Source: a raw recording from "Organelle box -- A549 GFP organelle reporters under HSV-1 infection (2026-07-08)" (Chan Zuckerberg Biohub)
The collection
Live A549 human lung adenocarcinoma cells, each well carrying one GFP-tagged organelle marker, were left uninfected or given mCherry-tagged herpes simplex virus 1 (HSV-1) at MOI 3 and filmed on a spinning-disk confocal. For this marker there are 32 infected fields (wells B3, C3) and 18 uninfected fields (wells A3, D3).

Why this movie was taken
It is one infected field of many, not chosen for what it shows, and may be uneventful. Top left: GFP-tagged TOMM70 (mitochondrial outer membrane), a maximum projection that may not span the cells' whole depth. Top right: label-free phase, one plane. Bottom left: the virus's mCherry, which fills infected cells, one plane. Bottom right: Hoechst (DNA), one plane. Seven frames, at 0, 3, 6, 9, 12, 15 and 18 h after virus was added; 0.351 µm per pixel. Cells can move, divide or detach unseen between frames. Fluorescence is shown with gamma 0.7 at fixed contrast, and the brightest parts can saturate; bleaching, drift and focus are uncorrected.

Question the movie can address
Do the virus signal, mitochondria, nuclei and cell shape change over 18 h after virus is added, and if so when and in which cells?

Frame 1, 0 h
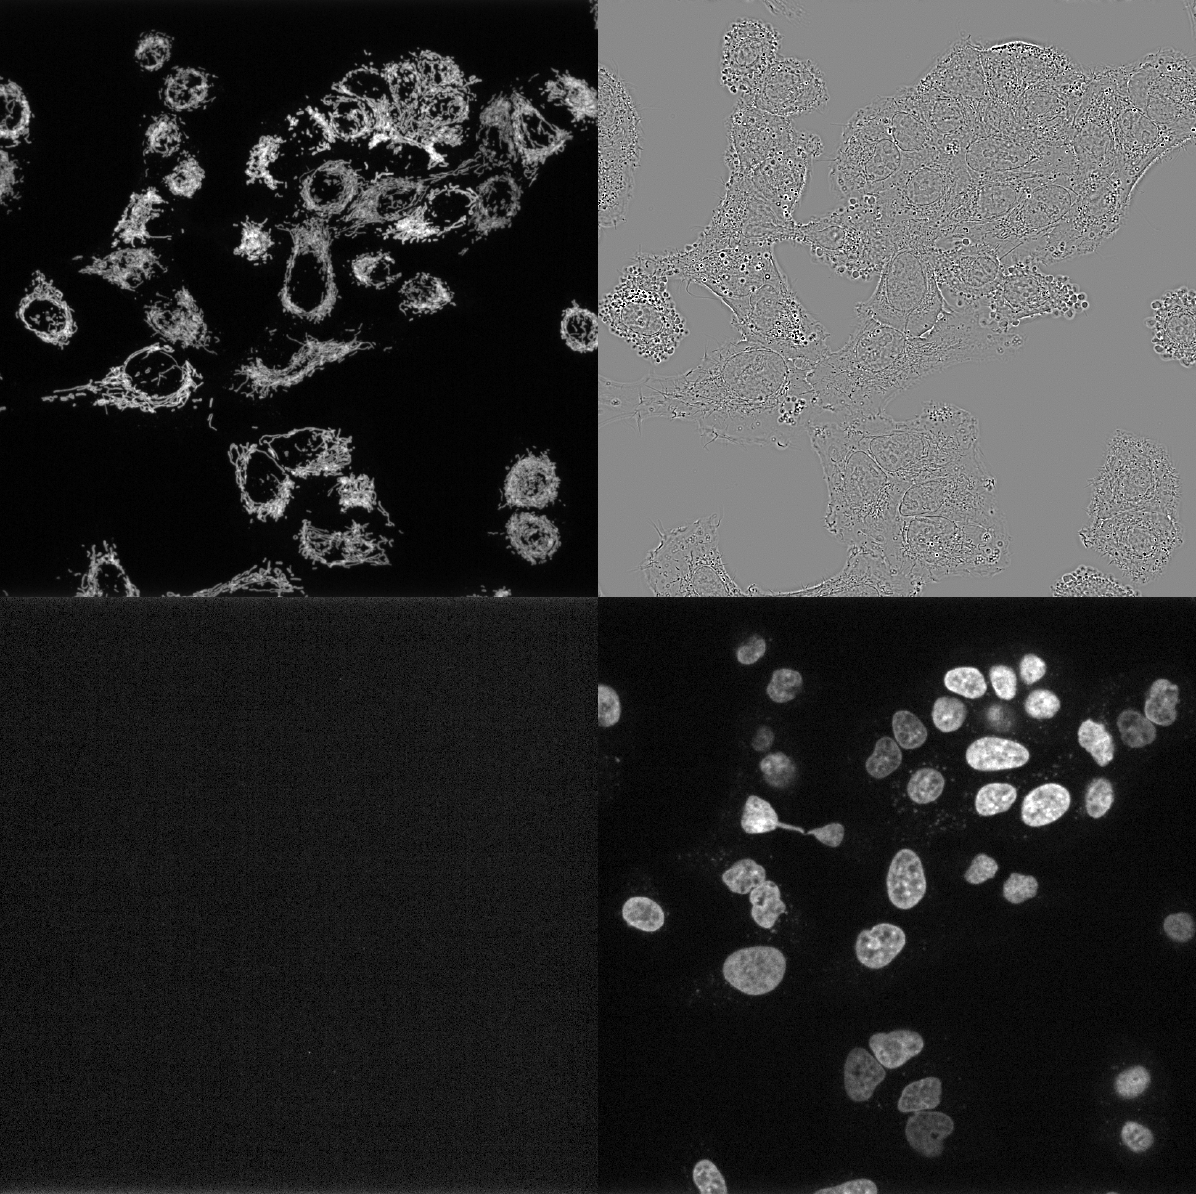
A549 cells, an epithelial-type lung cancer line, are at the starting point of an HSV-1 infection. In other work, HSV-1 fuses with the host cell, its capsid rides microtubules to a nuclear pore, and the injected genome is transcribed in immediate-early, early and late waves; viral DNA replication compartments then displace host chromatin. TOMM70 is an outer-membrane receptor that helps import mitochondrial precursor proteins and also takes part in antiviral MAVS signalling, but here it mainly serves to outline the mitochondria. The experiment asks whether that network, the nuclei and cell attachment change as viral gene expression builds.

No cell yet shows mCherry above background, as expected before the virus has had time to express its genes; this cannot show which cells virions have reached. Mitochondria form threads and networks around most nuclei, extending into the periphery of spread cells, while compact cells hold denser, shorter-looking networks, partly because a projection overlays them. Chromatin is textured within well-defined nuclei, and none is clearly mitotic. The cells are flat and mostly clustered, but already uneven: several are crowded with vesicles or droplets, some nuclei are lobed, and a DNA bridge joins two nuclei, probably left by faulty chromosome segregation. These features predate any visible viral expression, so they are baseline variation rather than infection damage.

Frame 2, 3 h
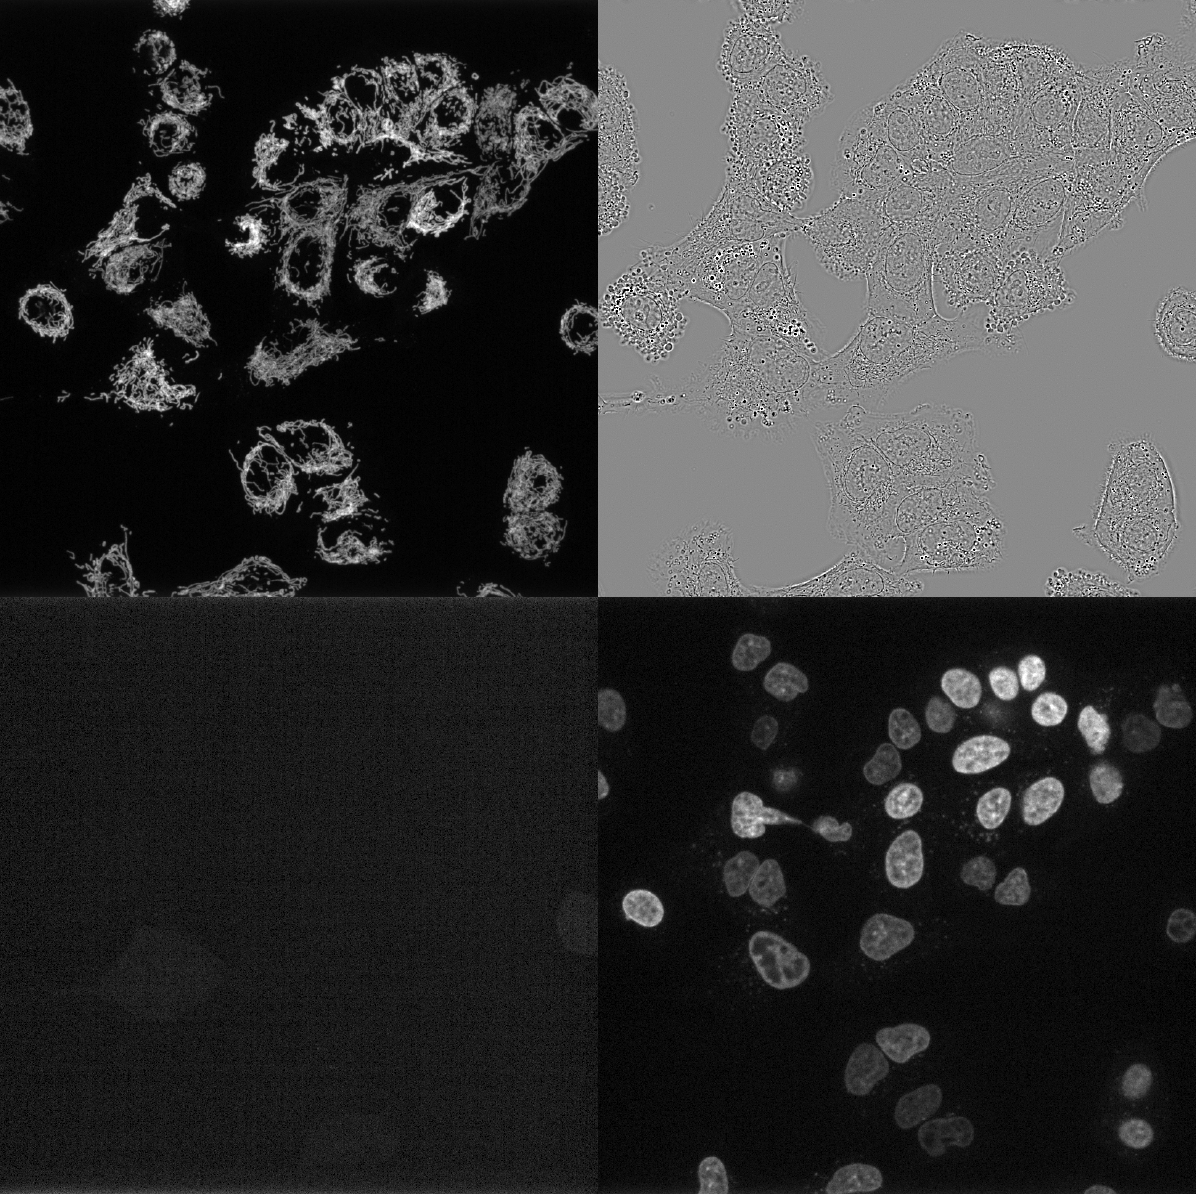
Viral gene expression has become detectable in a minority of cells. mCherry faintly fills the large spread cell at the lower left of the main cluster and, about twice as strongly, a cell at the right edge; the lowest cell of the lower group is just above background. Silent cells may still carry virus, since onset varies with how many genomes reach the nucleus and escape host repression.

In the large spread cell, evenly textured chromatin has given way to dark chambers separated by strands and a dense rim. This fits early viral replication compartments pushing host DNA aside, though Hoechst does not identify their contents. The right-edge nucleus looks rimmed and the lowest cell's nucleus has dark chambers too, so the nuclear change tracks the virus signal.

The large cell's mitochondria have mostly left its long process and form a dense mass beside the nucleus. The process itself persists as a thin strand, so the cell has drawn its contents inward without giving up that attachment. The right-edge cell keeps its perinuclear ring. Most other cells retain threadlike mitochondria and remain spread; the DNA bridge persists. General Hoechst dimming may be bleaching or focus.

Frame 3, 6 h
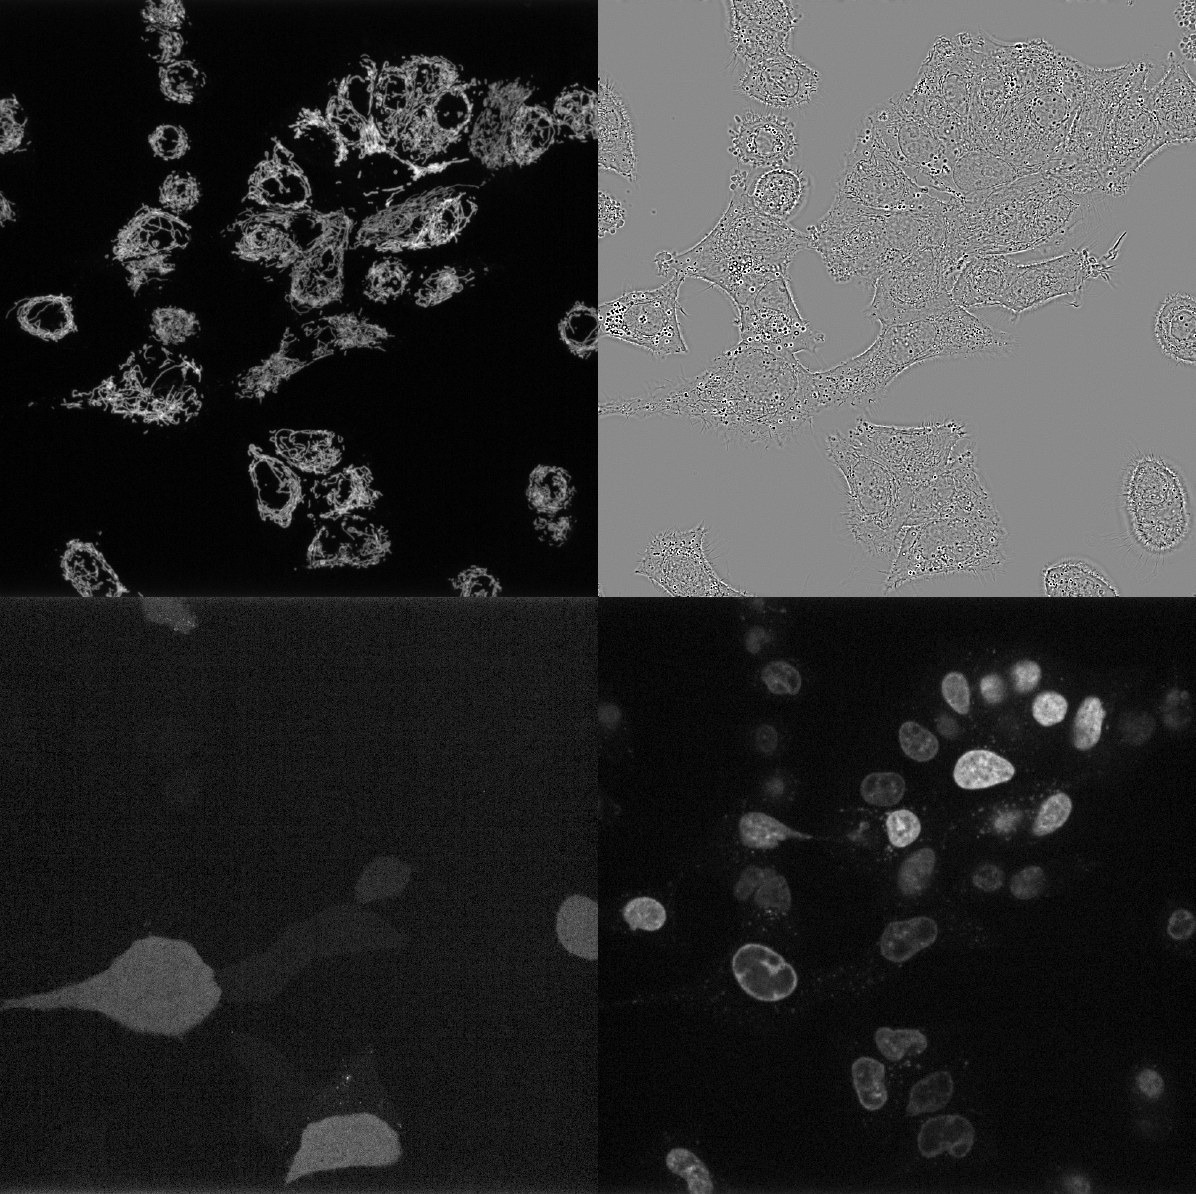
Viral gene expression is rising steeply in the early-expressing cells and beginning in others. mCherry has climbed strongly in the large spread cell, the right-edge cell and the lowest cell of the lower group; a cell at the top edge is now moderately positive. The elongated cell beside the large one, a small neighbour and others in the lower group are faint. This staggered onset probably reflects differences in genome delivery and host repression; by 6 h, spread from earlier-infected cells is unlikely to explain it. The first mCherry puncta appear in the top-edge cell and in a faint cell of the lower group, so they do not need a high expression level; they could be aggregates, vesicles or viral assemblies.

In the large cell's nucleus, the separate chambers have given way to a nearly continuous cavity, with chromatin pressed into a smooth rim and an inward fold. This fits replication compartments enlarging and merging, which in other cells happens from about 4 h (PMC6832731). The lowest cell's nucleus is also hollowed.

The large cell's mitochondria extend into its process again, so the earlier drawing-in was reversible. Strongly positive cells keep threadlike mitochondria and remain attached. Bubbly margins have smoothed in several cells, including mCherry-negative ones, and one compact upper-left cell has rounded while its mCherry is barely detectable. The two-cell pair to the right of the lower group has shrunk to one oval outline with retraction fibres, though its mitochondria still form two networks.

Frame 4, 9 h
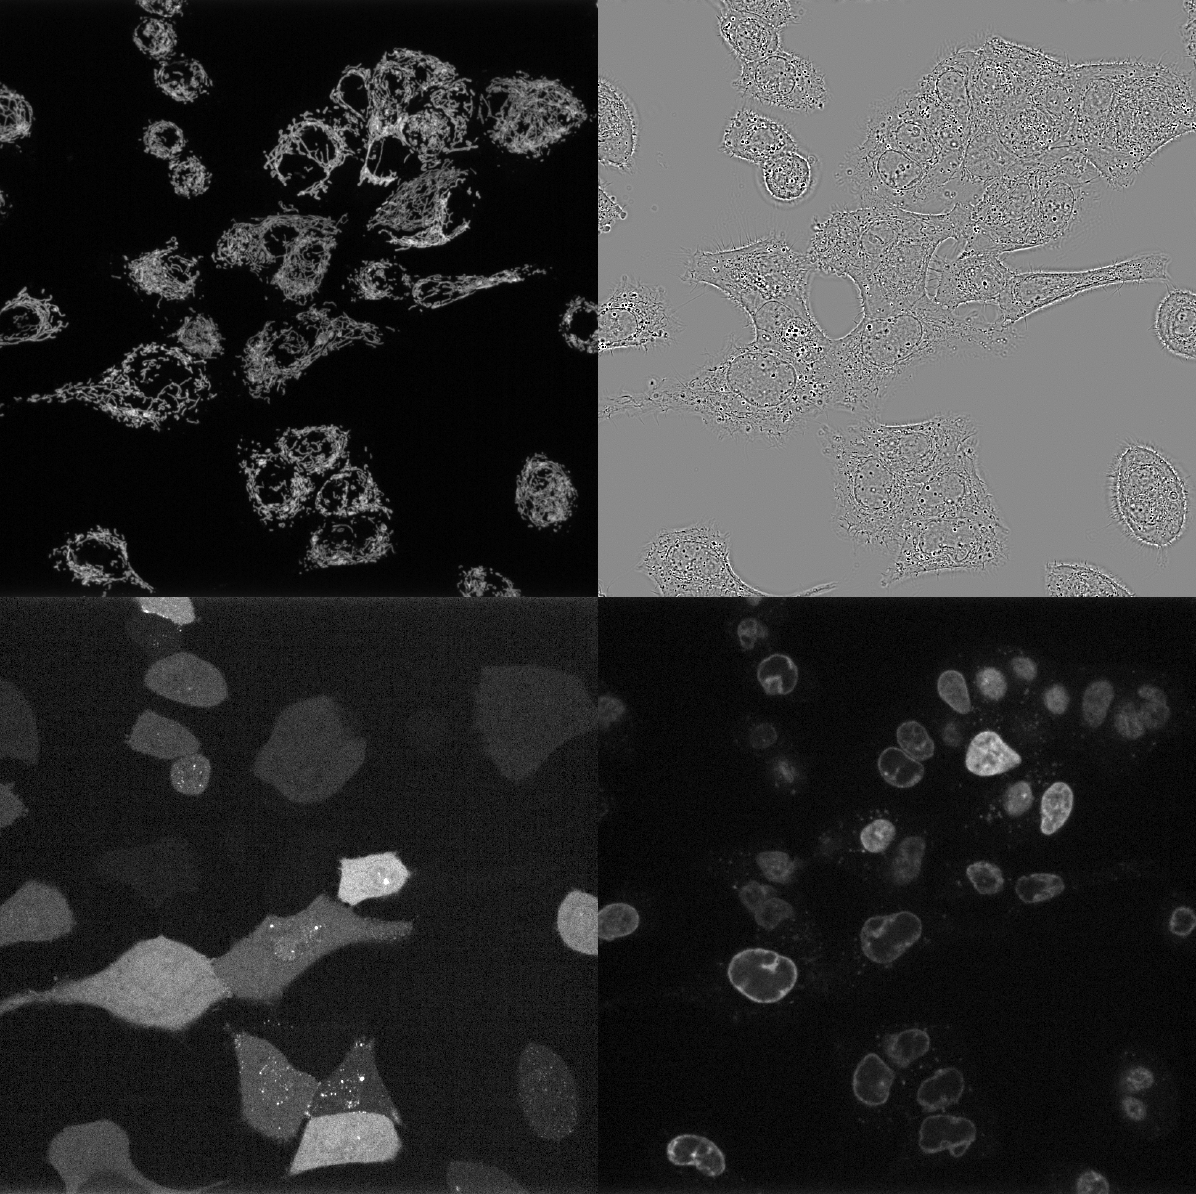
Neighbouring cells now appear to be fusing. At the upper right of the main cluster, three cells that had separate mitochondrial networks at 6 h share one evenly filled mCherry body with three nuclei and one network. Two cells on the left flank of the upper cluster and the pair right of the lower group have likewise become single bodies, their nuclei moving from about 19 µm apart to about 10 µm. Viral fusion glycoproteins at the cell surface can cause this; it is rare with most wild-type HSV-1 and marked in syncytial mutants (PMC5962101), and the strain here is not stated. One mCherry plane cannot prove membrane merger.

Viral expression has spread to much of the field. The small neighbour of the elongated cell rises about 15-fold and overtakes the large early cell, which rises about 2.5-fold. Most new positives are probably late-onset cells from the original inoculum.

Chromatin is rim-like across the lower group, in the small bright cell and in the oval upper-left cell. One nucleus of the left-flank pair is hollowed while its partner still has filled patches. The strongly stretched cell has a partly hollowed nucleus without visible mCherry, so nuclear remodelling can precede the reporter and this cell is no uninfected comparison. Several other mCherry-negative cluster cells keep filled nuclei.

Puncta are more numerous. Infected cells remain attached, but mitochondria in the lower group have broken into about twice as many separate pieces. The DNA bridge is no longer visible.

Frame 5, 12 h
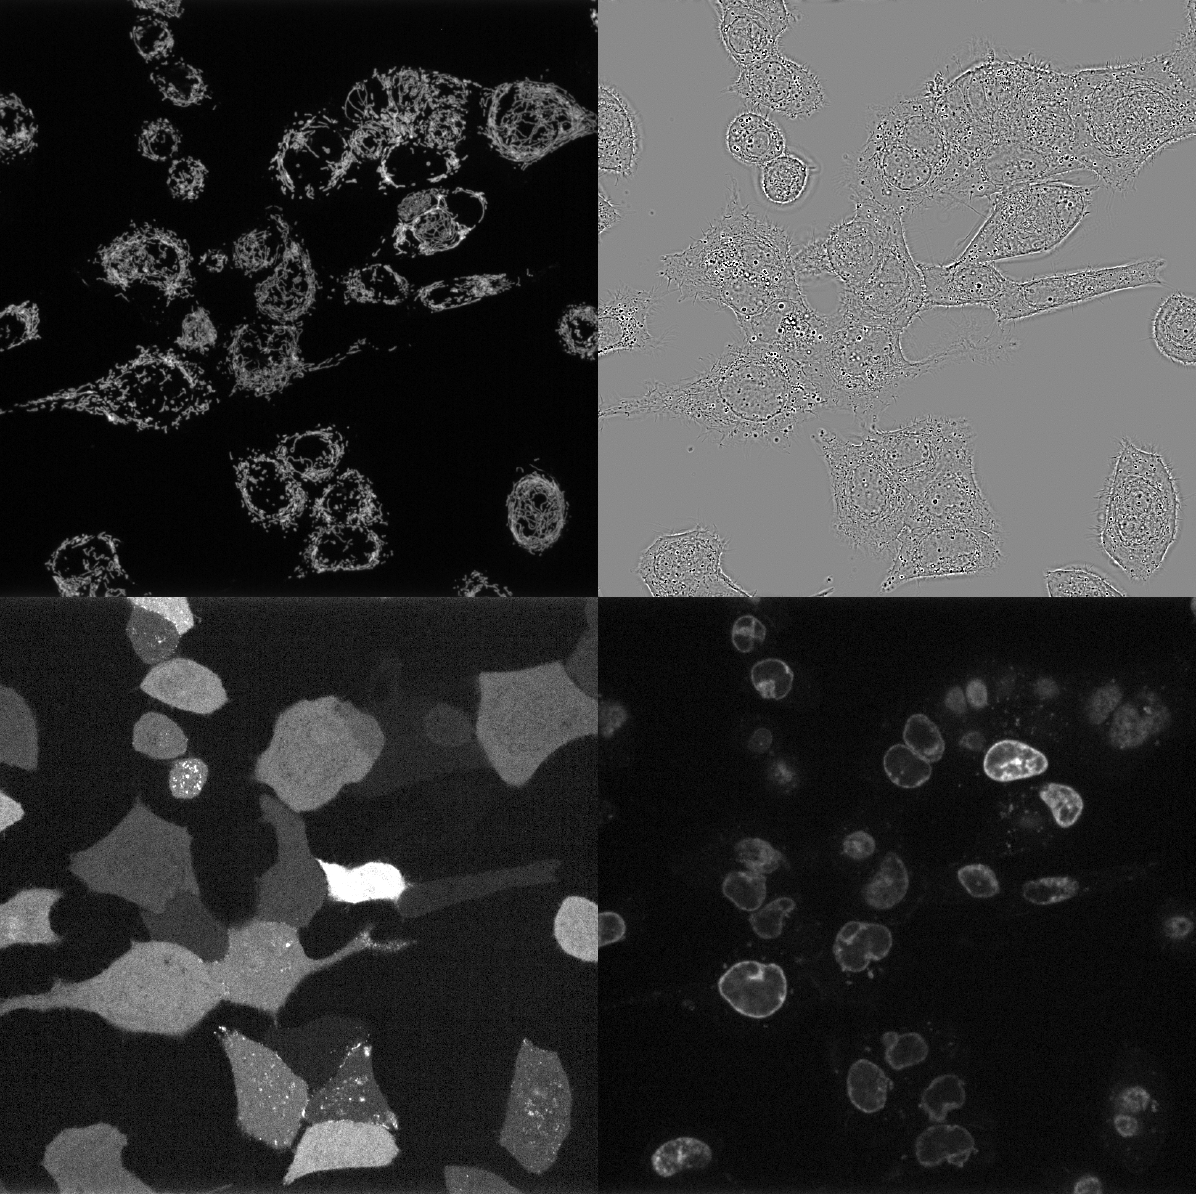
Viral expression is now reaching most of the field. The vesicle-rich cell above the large early cell, its neighbours and the stretched cell beyond the small bright one are newly or more clearly positive, while the small cell has saturated. The large cell's signal has levelled off, perhaps as synthesis slows or turnover catches up. New positives could be late starters, cells infected by progeny or partners in a fusion.

Nuclear hollowing follows expression into the vesicle-rich area and upper cluster, and some lower-group nuclei have become indented or budded. Two main-cluster nuclei that were filled at 9 h now have a bright rim, dark chambers and coarse clumps although their cells are barely mCherry-positive, so remodelling again runs ahead of the reporter.

The fused bodies have reorganised: at the upper right and to the right of the lower group, long mitochondria form one cage around all the nuclei. Mitochondria in the large cell and lower group are increasingly short and dispersed. This suggests that fragmentation, probably fission or lost microtubule support, does not simply follow mCherry level.

In the cell with the lower of the two remodelling nuclei, compact balls of dimmer mitochondria sit inside a looser, brighter network. A neighbour with dim mitochondria lay alongside it earlier, so that neighbour may have rounded against, over or into it.

The large cell's neighbour has retracted, leaving a thin branched process, and a second upper-left cell has rounded beside the one rounded since 6 h. Puncta gather at several cell edges in the lower group.

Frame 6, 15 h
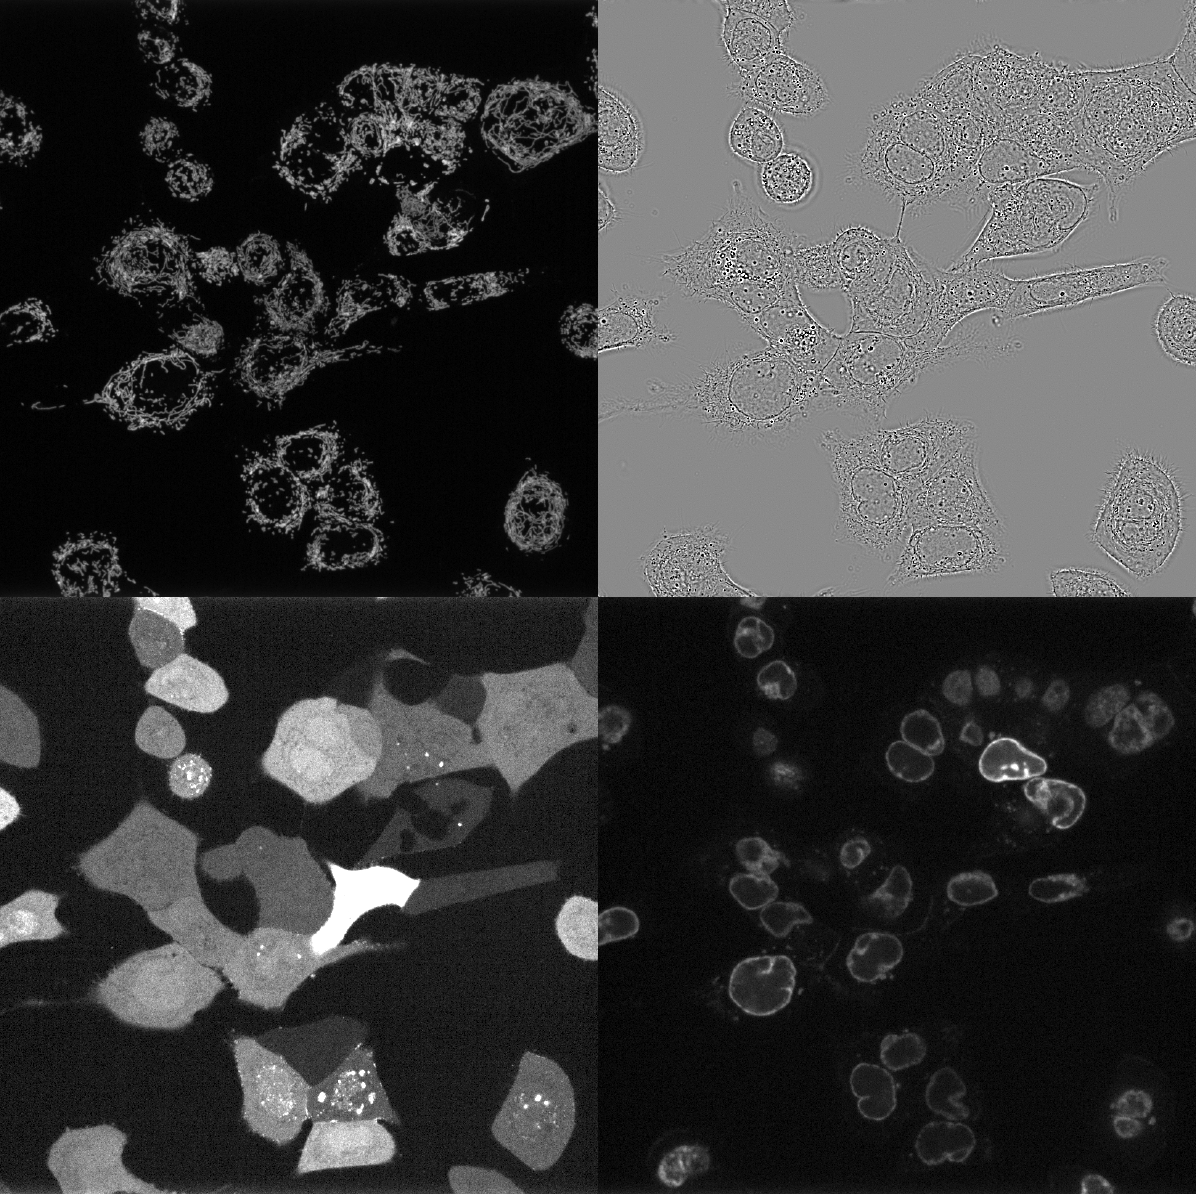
Infection is now overtaking the last holdouts. In the two main-cluster nuclei that had begun to open into chambers by 12 h, the cavities have enlarged, with DNA pressed to a bright rim and a few residual clumps, as expected if replication compartments are expanding. mCherry also rises across the cells around them, from barely visible, although the lower one stays faint. That cell's nucleus is bent into a C and its mCherry has dark gaps beside it, which could be vacuoles but coincide with the dim-mitochondria body seen at 12 h.

In several longer-expressing cells, including the large early cell and the bright two-nucleus body of the upper cluster, mCherry is now about 1.2 times stronger over the nucleus than in the cytoplasm. The tagged product may be accumulating there, though a thicker nuclear region could contribute.

In one lower-group cell and in the two-nucleus body to its right, puncta have become fewer, larger bodies near the nuclei, which favours aggregation or vesicle fusion over outward-moving assemblies; in the other punctate cell of that group most have left the imaged plane or dispersed.

The large cell's process has thinned, yet longer mitochondria again wrap its nucleus, so fragmentation is not a one-way stage marker. The lower group remains short-threaded. The saturated cell has extended a new arm, so high expression has not stopped shape change. The three-nucleus body still has a distinct border with the punctate cell on its left.

